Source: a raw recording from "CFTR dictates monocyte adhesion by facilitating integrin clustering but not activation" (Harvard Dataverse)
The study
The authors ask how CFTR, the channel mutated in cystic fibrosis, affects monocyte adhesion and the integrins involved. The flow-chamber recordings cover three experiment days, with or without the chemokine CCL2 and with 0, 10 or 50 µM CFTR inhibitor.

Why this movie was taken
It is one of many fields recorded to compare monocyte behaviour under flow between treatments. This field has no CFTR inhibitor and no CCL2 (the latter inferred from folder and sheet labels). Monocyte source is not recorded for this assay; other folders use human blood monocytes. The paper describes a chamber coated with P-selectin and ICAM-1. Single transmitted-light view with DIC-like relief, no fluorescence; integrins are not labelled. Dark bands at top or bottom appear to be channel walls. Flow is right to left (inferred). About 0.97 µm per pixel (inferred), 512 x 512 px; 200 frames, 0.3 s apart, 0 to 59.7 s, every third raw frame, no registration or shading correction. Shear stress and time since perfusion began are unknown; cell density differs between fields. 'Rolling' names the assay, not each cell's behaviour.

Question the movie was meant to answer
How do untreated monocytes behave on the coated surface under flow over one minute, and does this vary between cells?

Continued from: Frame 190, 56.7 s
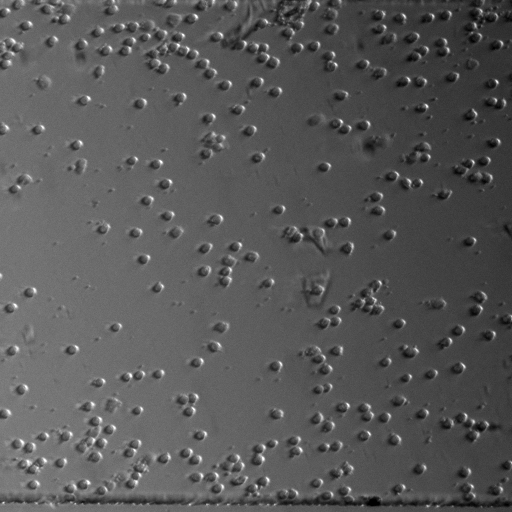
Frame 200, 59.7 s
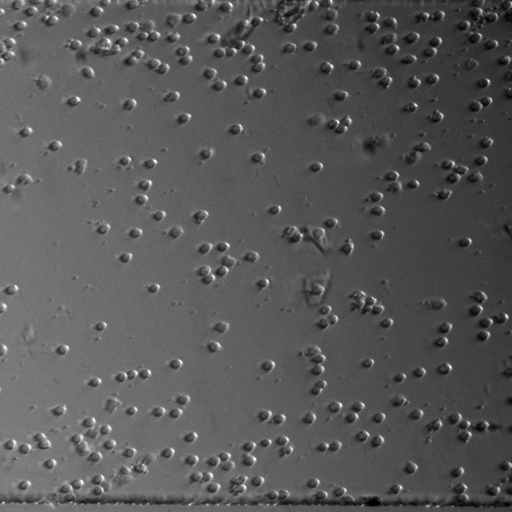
The monocytes end the minute rolling at their starting pace, but about a third fewer remain on the surface. Lone rollers still mostly cover 5–14 µm in 3 s, and most flat cells and several lone round ones have not moved, so a mixture of holding and rolling persists without CCL2 while losses exceed arrivals. Differences in PSGL-1 or basal β2-integrin activity between cells could produce the mixture, but neither is labelled.

Shared contact again fails to secure cells. The four-cell group above mid-field, which had crept only about 10 µm all movie, slides past a held cell as one clump at 57.0–57.3 s and is gone by 57.6 s, while that cell stays exactly in place. Tethers probably failed together under shared load, ending adhesion that looked almost firm. At the compact cluster, a core cell that had held for most of the minute slips about 10 µm by 57.0 s as a roller presses against it, then holds again; contact may have dislodged it.

In the long upstream-to-downstream chain near the upper wall, a granular clump appears to slip roughly 55–60 µm and stop against cells further along by 58.8 s. At lower mid-field two members of a trio roll off as the third holds.

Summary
Monocytes roll here because PSGL-1 bonds to P-selectin form ahead as others break behind, while firm holding is expected to need activated β2 integrins on ICAM-1. From 0 to 59.7 s most round cells rolled downstream at about 2–5 µm/s, with no general slowing and no rise in the number of stationary cells. Rolling was jerky: cells slipped tens of µm and were caught again, sometimes on open surface (6.3–6.6 s, 32.4–34.5 s), probably as the last tethers failed and new ones formed. Most flat cells, several lone round cells and most of a compact cluster's core held throughout. Held cells delayed arrivals, but many left within seconds (27.0–28.8 s), and round cells slid past held ones without dislodging them (34.5–38.1 s). Clusters lost members singly or together: a four-cell group that had crept only about 10 µm in 56 s broke loose as one clump at 56.4–57.6 s while a neighbour stayed. About a third of the cells were lost over the minute, roughly 370 falling to 240, so losses exceeded arrivals.

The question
Untreated monocytes mostly roll slowly and intermittently, a minority (about a quarter to a third at any moment) hold, and others slip, detach or are recaptured. Behaviour clearly varies between cells, even between touching neighbours: in a row of three, the middle cell left while both neighbours rolled on (36.3–36.9 s). The movie answers the behavioural question clearly for this one field; 0.0, 2.7, 11.7, 38.1 and 59.7 s show rolling and holding best. It answers only partly why cells differ, because integrins and ligands are unlabelled, shear is unknown, and cells entered before recording. It says nothing by itself about CFTR or CCL2. Measured the same way, two other untreated fields also had only about 22–32% of cells stationary over 2.4 s, against 75–82% in one CCL2 field, so the rolling seen here is typical of untreated fields and firm holding is probably the minority state for lack of chemokine.

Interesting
1. Nearly all flat cells held all minute without obvious further spreading. They could be monocytes with integrins activated at baseline or by P-selectin itself, which alone activates β2 integrins on neutrophils (PMC9692129), or damaged or different cells. The holding is certain, the cause is not. Viability and CD14 staining, activation-specific β2 antibodies and β2 or ICAM-1 blockade would separate these.

2. Touching cells sometimes let go together (56.4–57.6 s), and one clump travelled at tens of µm/s (46.5–49.2 s). Contact may transfer load or raise drag rather than strengthen adhesion, though unseen collisions could also release groups. I am moderately confident of the pattern. Faster imaging, diluted cells and blocking L-selectin, which mediates leukocyte–leukocyte tethering elsewhere, would test this.

3. The population thinned while most holders remained. Tracked rollers entered and left the field in about equal numbers, so detachment within the field probably outpaced recapture. Two other untreated fields gained about 10% instead, so thinning is not a general property of untreated cells. The decline is firm, its cause is not; tracking captures and detachments at known shear and constant cell supply would test it.

